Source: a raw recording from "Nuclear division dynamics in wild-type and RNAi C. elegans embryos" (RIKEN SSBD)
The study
A collection of 3D time-lapse DIC recordings of early C. elegans embryos, either wild type (N2) or with one gene silenced by RNAi, made to measure nuclear division dynamics. Wild-type recordings in the same collection serve for comparison.

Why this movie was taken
It is one recording of many, and was not selected for what it shows, so it may be uneventful. The embryo has had pbs-6 (C02F5.9), a gene encoding a proteasome beta subunit, silenced by RNAi. Imaging is label-free DIC: there is no fluorescent marker, and contrast comes from optical differences within the sample. The six panels are six focal planes of the same embryo, 3.5 µm apart, in reading order, so a nucleus can pass from one panel to the next. Scale 0.158 µm per pixel; anterior is not marked. There are 179 frames, 40 s apart, from 0 to 118.7 min of recording; time since fertilisation is not recorded. Each frame was shrunk and divided by its median brightness, so overall brightness changes should not be interpreted. In this copy 112 frames are missing and appear black, leaving about 67 usable; the black gaps are not biological and events within them cannot be seen.

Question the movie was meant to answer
When and where do nuclei appear, move and divide in an early embryo after pbs-6 RNAi, and does this differ from wild type?

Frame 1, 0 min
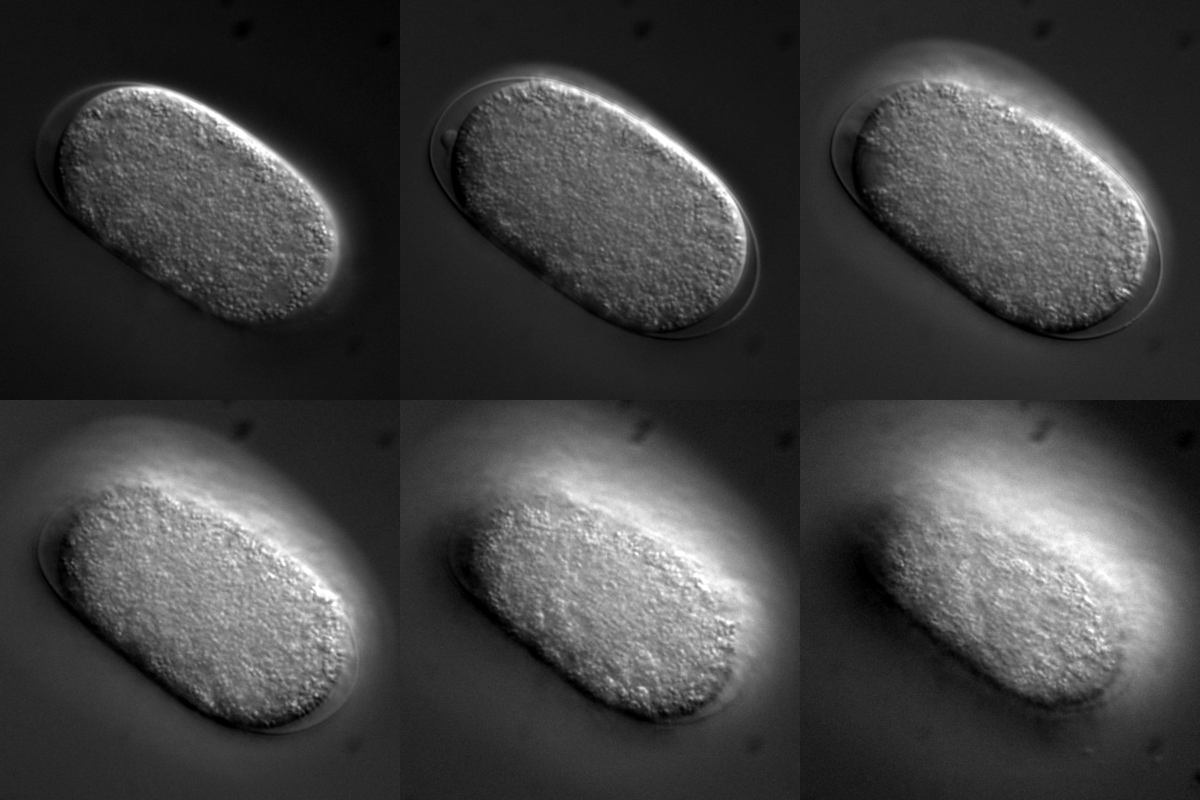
This is a one-cell *C. elegans* embryo inside its eggshell, its cytoplasm packed with the yolk and lipid granules that give DIC its rough texture. Nuclei exclude those granules, so they would appear as smooth discs. Normally, fertilisation triggers completion of two meiotic divisions, which expel polar bodies, usually at the future anterior. Egg and sperm pronuclei then form, the egg pronucleus migrates to meet the sperm's near the posterior, and the zygote divides asymmetrically into a larger AB and a smaller P1.

The experiment depletes PBS-6, a beta subunit of the 20S proteasome core. In other work, proteasomes destroy ubiquitin-tagged securin and cyclin B, allowing chromosome separation and M-phase exit, and clear the meiotic katanin MEI-1 before mitosis. Poor depletion could leave division near normal; strong depletion could stall meiosis or prevent pronuclei from forming.

At this moment the cell is undivided, with no furrow and no convincing pronucleus in any of the six planes; granules run almost uniformly through its interior. A small body between the cell and shell at one end is probably a polar body, tentatively marking the anterior. The zygote may therefore be in late meiosis or just before pronuclei appear, but a single frame cannot separate a normal early stage from an arrest.

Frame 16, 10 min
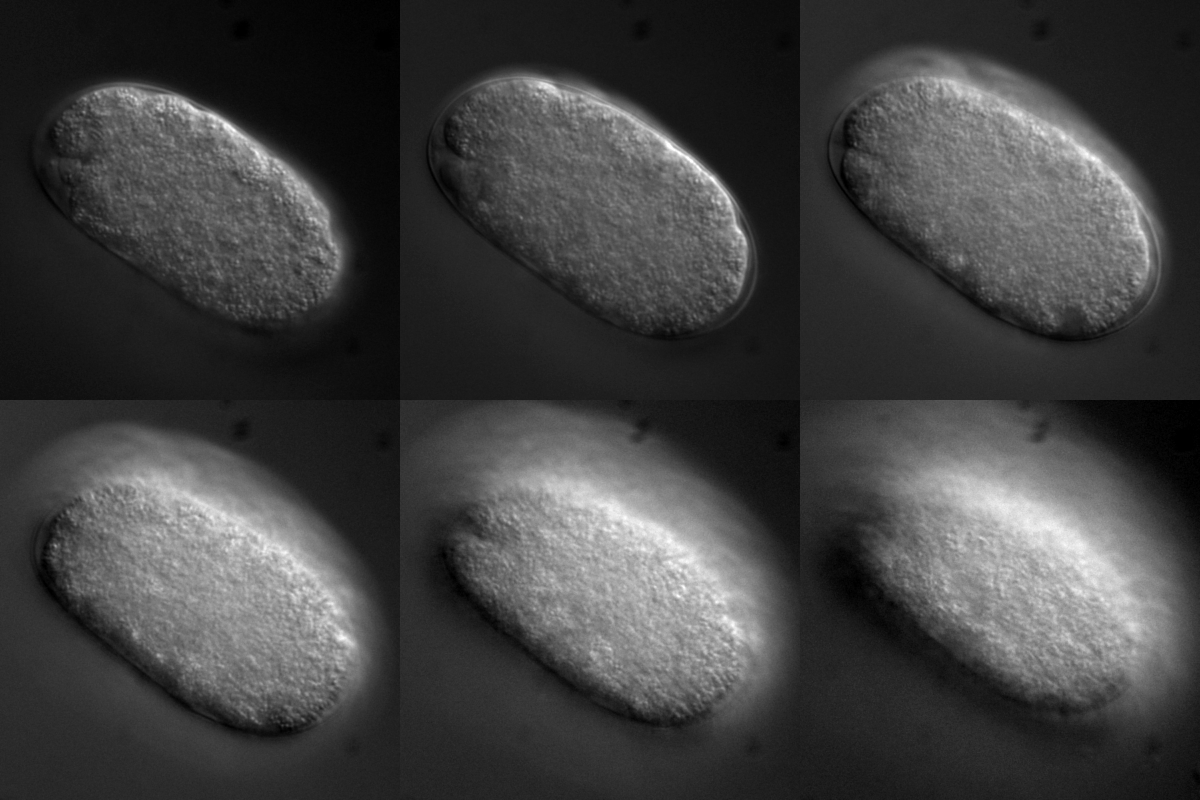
The zygote's cortex has become contractile. Its outline was smooth at 0 min, but shallow dents now interrupt it along one flank and at both ends, and the cell has spread into the spaces it had left at the shell's poles. In wild-type zygotes, RhoA-driven actomyosin ruffling of this kind begins as meiosis finishes and pronuclei form. Here it probably means that the cell cycle has moved on despite pbs-6 RNAi, which weakens the idea of a complete early meiotic arrest.

A small granule-poor patch now lies against the cortex near the presumed posterior end, and a less distinct one lies beside the notch at the polar-body end. They are where young sperm and egg pronuclei would be expected, but neither has a clear round border, so cortical clearing or an infolded surface could explain them. No pronuclear migration or cleavage is visible yet, and the steps between these two frames were not seen.

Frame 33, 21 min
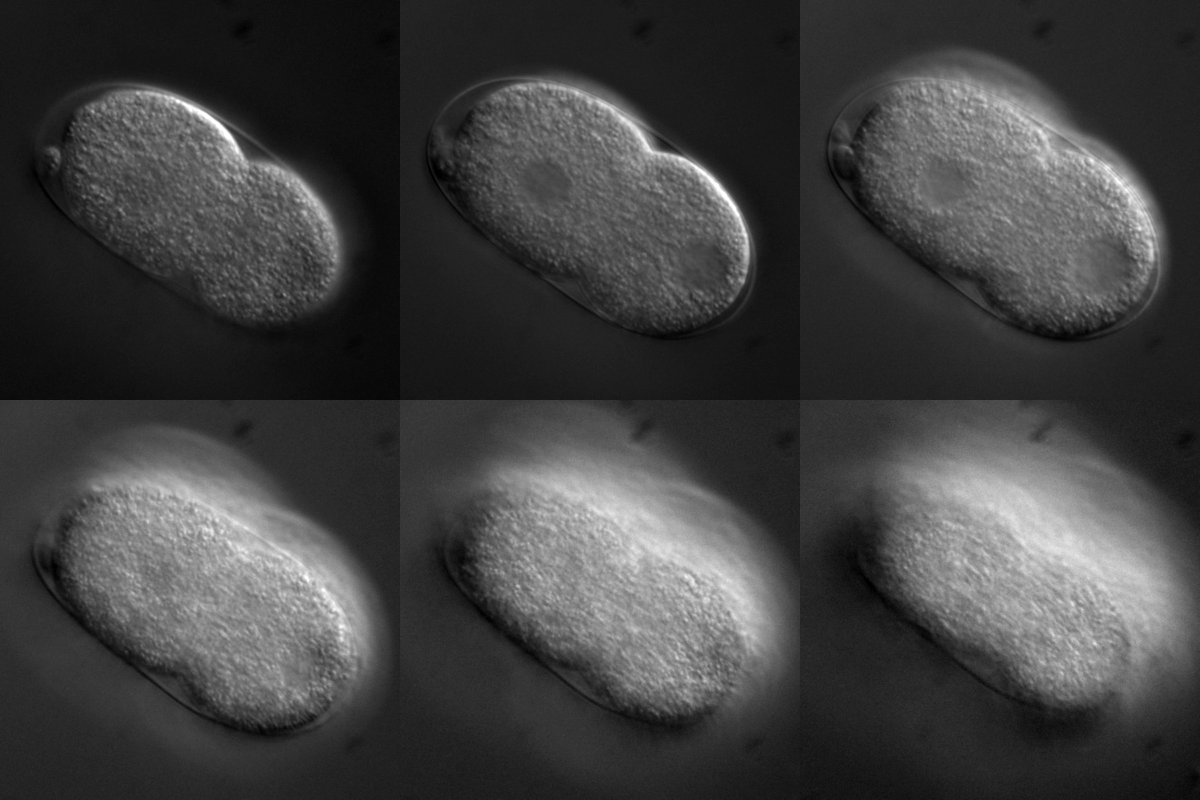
The zygote has formed two pronuclei, the egg pronucleus has begun to migrate, and the cortex is in pseudocleavage, a transient constriction before mitosis. The posterior patch seen at 10 min is rounder at 12 min, supporting its identity as the sperm pronucleus. By 15 min a small egg pronucleus is also visible beside the anterior cortex, and by 19 min it has moved about 7 µm inward. Both pronuclei are larger and clearer by 21 min, as expected of nuclei importing protein and excluding granules, while the sperm pronucleus stays near the posterior cortex.

The ruffles have given way to one deep fold between the pronuclei. It is deepest at 19 min and slightly shallower at 21 min, with no membrane crossing the cell, which argues against cytokinesis. In wild type, actomyosin flowing anteriorly during polarisation produces this furrow, so polarity is probably being set up here.

The refractile bodies beside the anterior end are now clearer and fit polar bodies. Proteasome function has evidently sufficed to reach interphase, perhaps because depletion is partial. The pronuclei have yet to meet.

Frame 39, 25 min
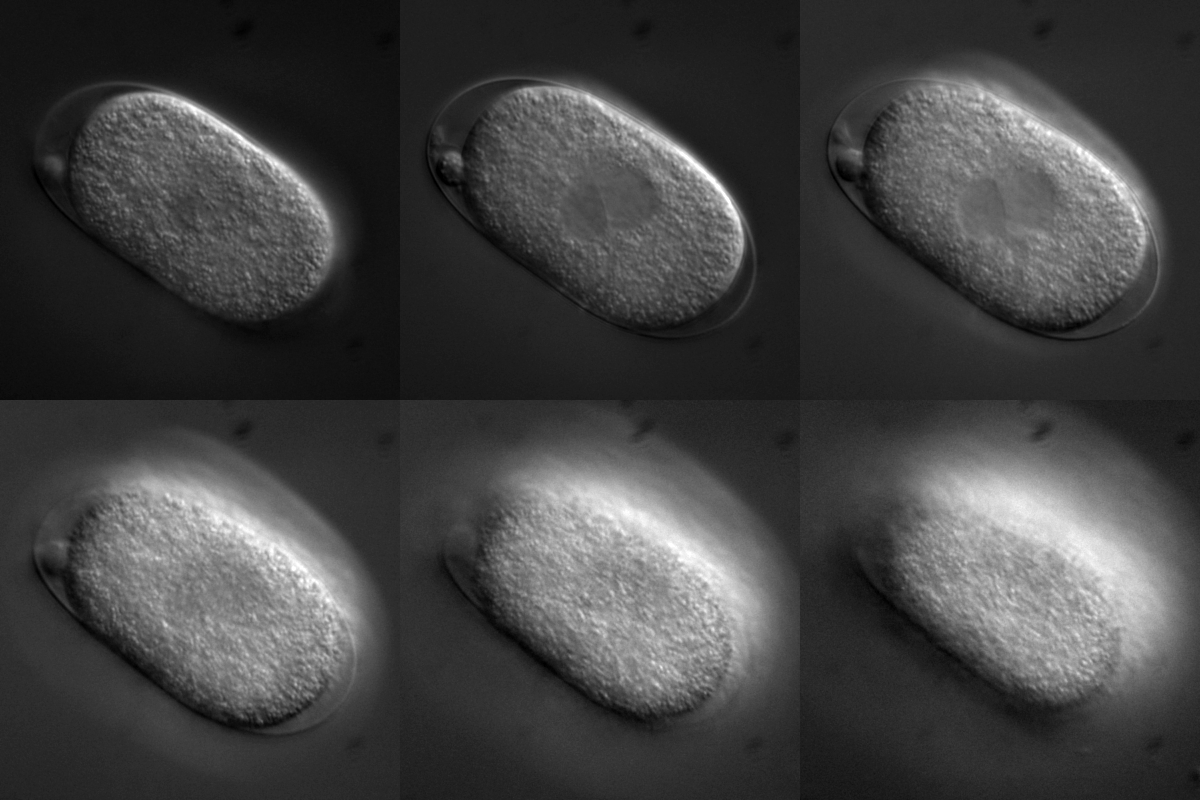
The two pronuclei have met and been carried to the cell centre. The egg pronucleus moves posteriorly at about 1 µm per minute around 20 min and 3 µm per minute by 23 min, then covers 12 µm in the next 80 s and abuts the sperm pronucleus in the posterior half at 24 min. By 25 min the pair has moved about 9 µm forward to the centre, still separated by a clear boundary and tilted to the long axis, perhaps as rotation begins.

In wild type, the sperm-derived centrosomes nucleate microtubules, and dynein draws the egg pronucleus along them, so its late acceleration fits capture by the sperm aster. Dynein then pulls the pair to the centre and rotates it to align the spindle, although asters and motors are not visible here.

The cortex has relaxed: the furrow regresses without dividing the cell, confirming pseudocleavage, and the smooth zygote withdraws from both shell poles. The order of events is that of wild type, so no qualitative pbs-6 defect is evident. A stricter test is mitotic exit, which needs proteasomal cyclin B destruction.

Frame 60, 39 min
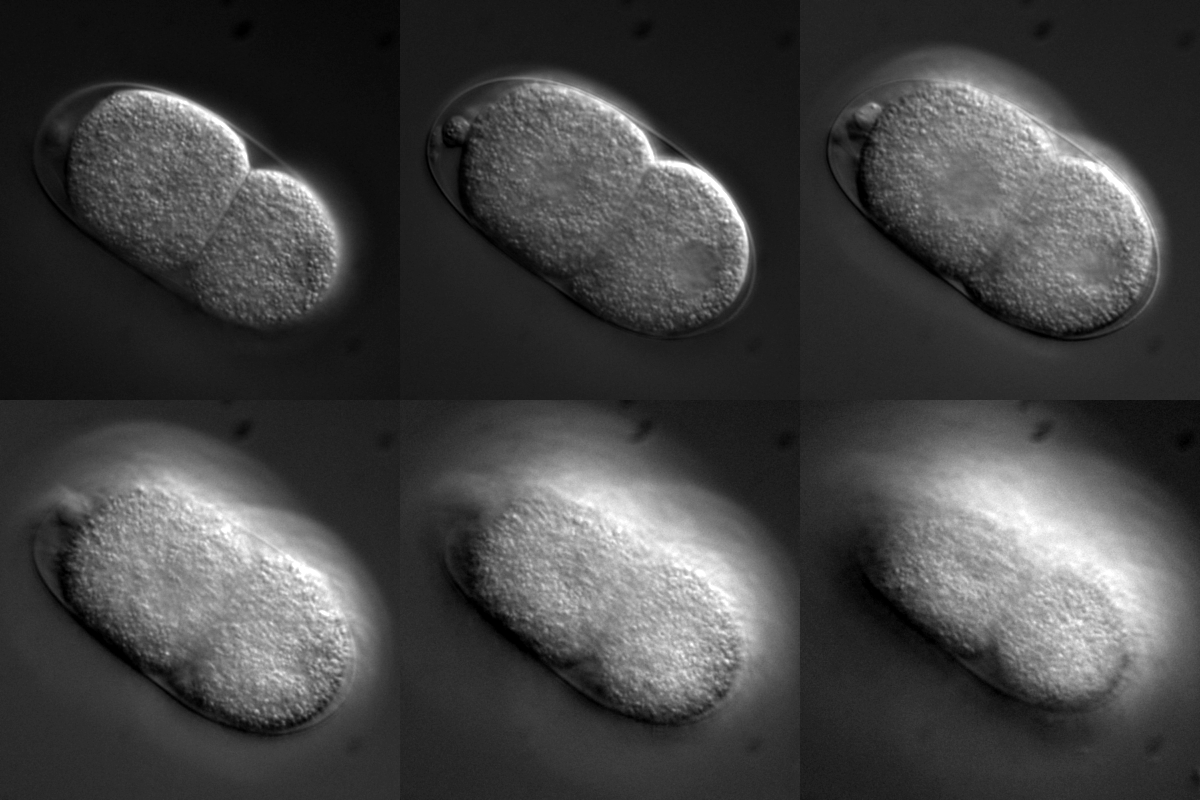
The zygote has gone through its first mitosis and divided asymmetrically, so it has passed the mitotic-exit test set earlier. By 30 min the two pronuclei and the boundary between them have gone, leaving a faint granule-poor zone; nuclear envelopes have probably broken down and a spindle formed. At 32 min a furrow indents both flanks posterior to the middle, and by 39 min a boundary separates a larger presumed AB from a smaller P1. This supports the anterior-posterior assignment.

In wild type, PAR polarity makes cortical pulling stronger posteriorly, displacing the spindle and hence the furrow. Anaphase requires proteasomal destruction of securin and cyclin B, so enough activity probably remains here. Pronuclear meeting to furrowing took 8 min. In wild-type recordings of this collection that open with the pronuclei just together, the furrow follows in about 5 to 6 min, so the first cycle may already be slow.

Each daughter has a granule-poor region: AB's is central and diffuse, P1's is more distinct near the posterior cortex. They probably contain re-forming nuclei, but neither is cleanly round, and centrosomal clearings may contribute. Their formation fell between usable frames.

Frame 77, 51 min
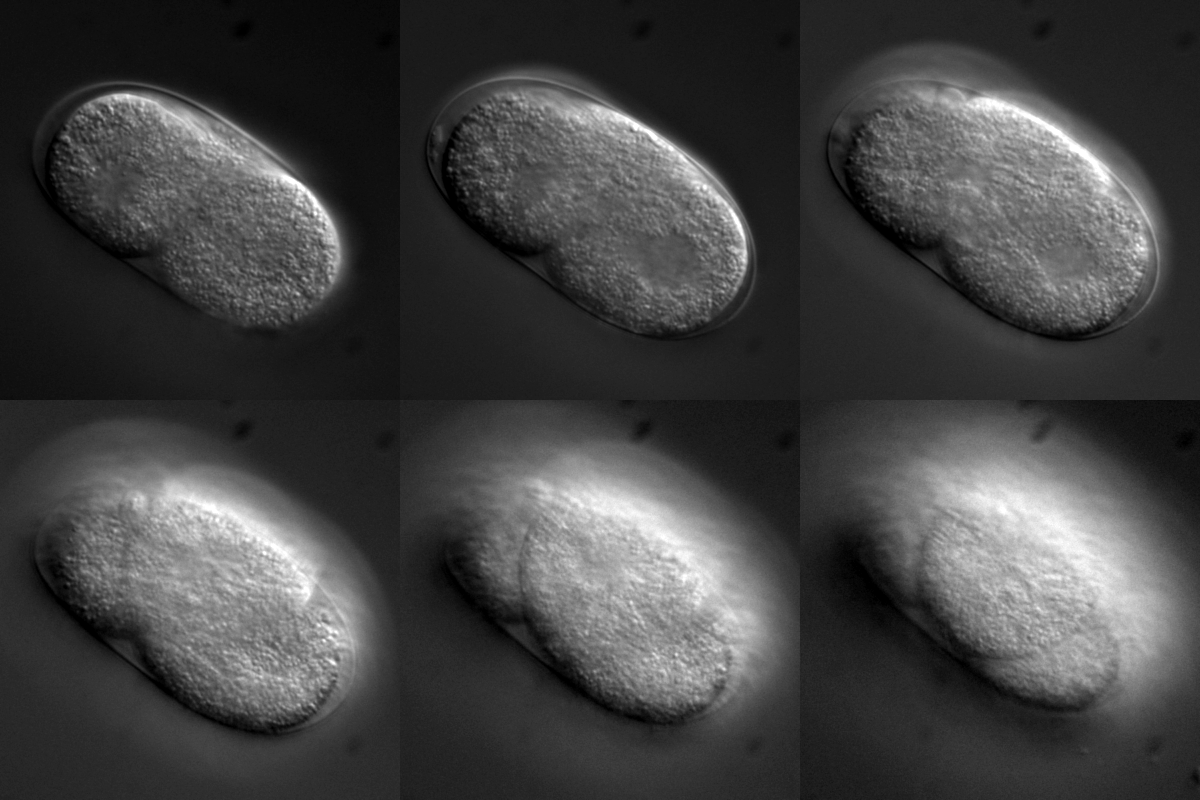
AB has cleaved, or is finishing cleavage, while P1 still appears undivided, making this roughly a three-cell embryo. By 44 min both cells hold smooth round nuclei, and P1's then moves from near the posterior cortex toward the cell centre, as centration does in wild type. AB's nucleus loses its round outline from 47 min and is reduced to a small irregular clearing by 49 min, marking mitotic entry. At 51 min one presumed daughter fills the anterior pole in the shallow planes, and another lies deeper and farther back, overlapping P1, with a curved boundary between them.

AB therefore divided partly along the viewing depth. In wild type its spindle starts transverse, and the confining shell skews it, pushing ABa forward and ABp over P1; that probably happened here. P1 keeps a nucleus, perhaps nearing mitosis.

AB dividing first shows that the normal asynchrony survives, attributed elsewhere to greater PLK-1 inheritance by AB and a replication checkpoint delaying P1 (PMC7859328). AB cleaved about 18 min after the first furrow, against 13 to 14 min in wild-type recordings of this collection. The division succeeds, but the cycle is longer.

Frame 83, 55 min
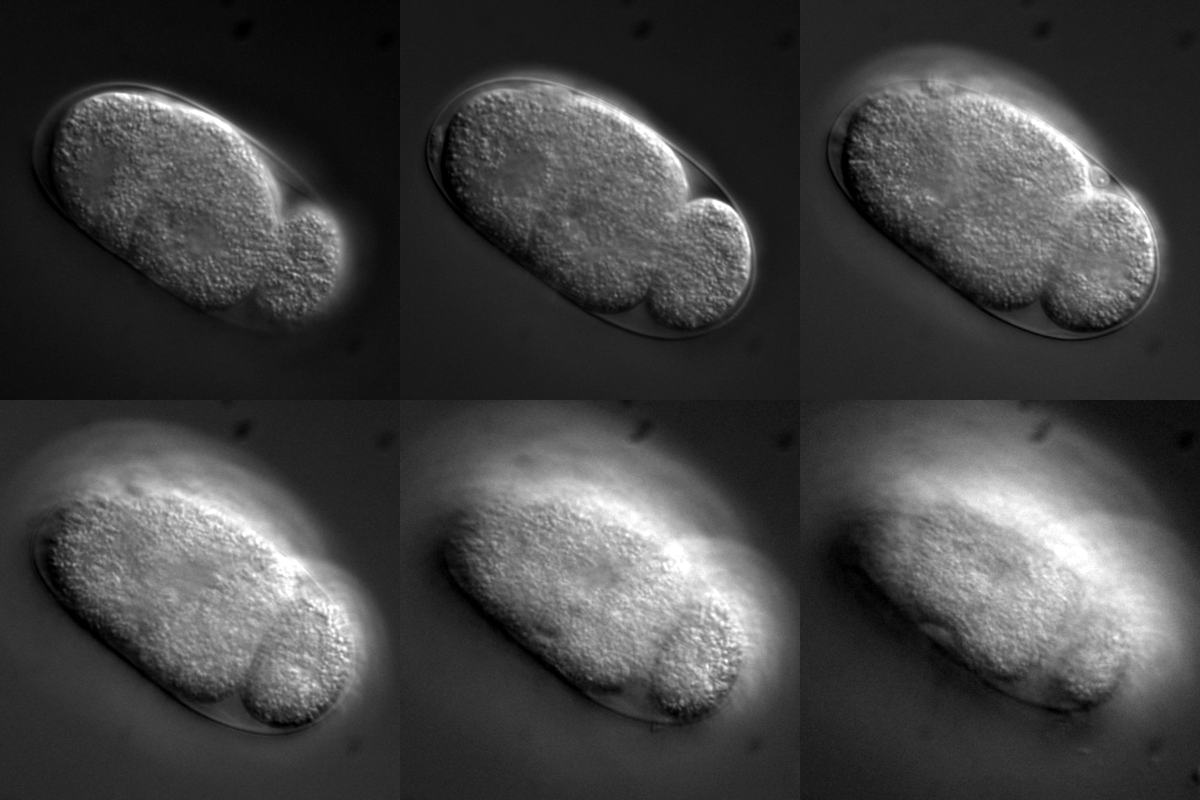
P1 has now divided asymmetrically, making this a four-cell embryo. P1's clearing is already stretched and fainter by 52 min, probably a spindle replacing the nucleus. By 55 min a small P2 fills the posterior pole, cut off by deep clefts from a larger presumed EMS, whose front boundary shows in the shallow planes. In wild type, PAR polarity again rotates and displaces the spindle here. AB had cleaved by 51 min, so P1's lag of roughly 1.5 to 5 min is compatible with the normal lag of about 2 min, and this third mitotic exit strengthens the case for substantial remaining proteasome activity.

The AB daughters are still staggered along the body axis as well as in depth. Their re-forming nuclei appear as faint clearings, the shallow one toward the anterior and the deep one about 12 µm away toward P2, which fits ABa and ABp. The deep cell's curved front edge, distinct until 52 min, is no longer visible, so the contact between the two cells cannot be traced; P1's elongation in the tight shell probably pressed them together.

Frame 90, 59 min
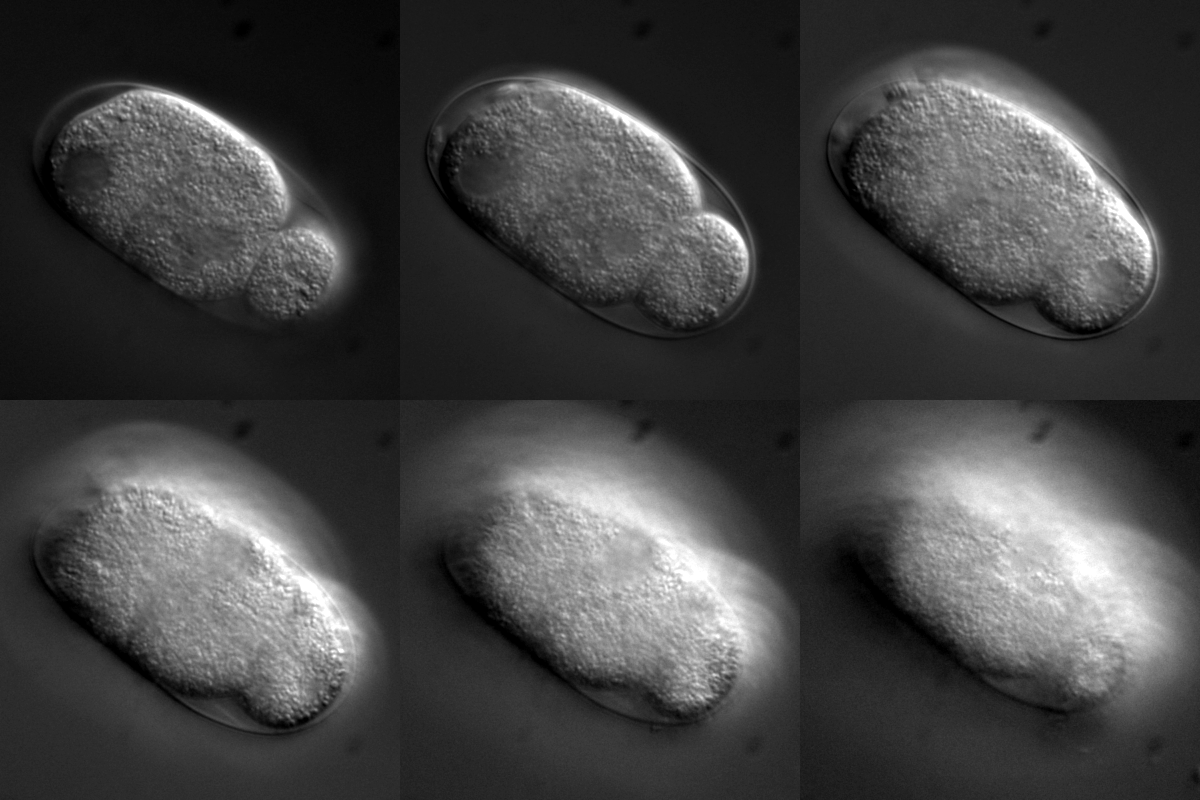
The embryo is in four-cell interphase, with its nuclei re-formed and its cells settling into closer contact. The shallow AB daughter's nucleus grows from a faint patch into a distinct smooth disc, and P2's clearing becomes more sharply bounded by 59 min. Fainter discs mark the probable EMS nucleus beside P2 and the deep AB daughter's nucleus. Nuclear import probably drives this expansion, and all four cells have evidently left mitosis, again consistent with substantial proteasome activity.

The AB nuclei move apart along the body axis, from about 12 µm at 55 min to 21 µm at 59 min, the shallow one toward the anterior pole and the deep one posteriorly toward P2. This supports the ABa/ABp assignment and probably reflects nuclei centring within their cells as well as the cells spreading once P1 had finished dividing.

On ABp's side, the deep cleft beside P2 has largely closed in the middle planes by 59 min, so the cells are probably relaxing and adhering after cytokinesis. In wild type, ABp–P2 contact permits APX-1 to activate GLP-1/Notch; signalling is not visible here.

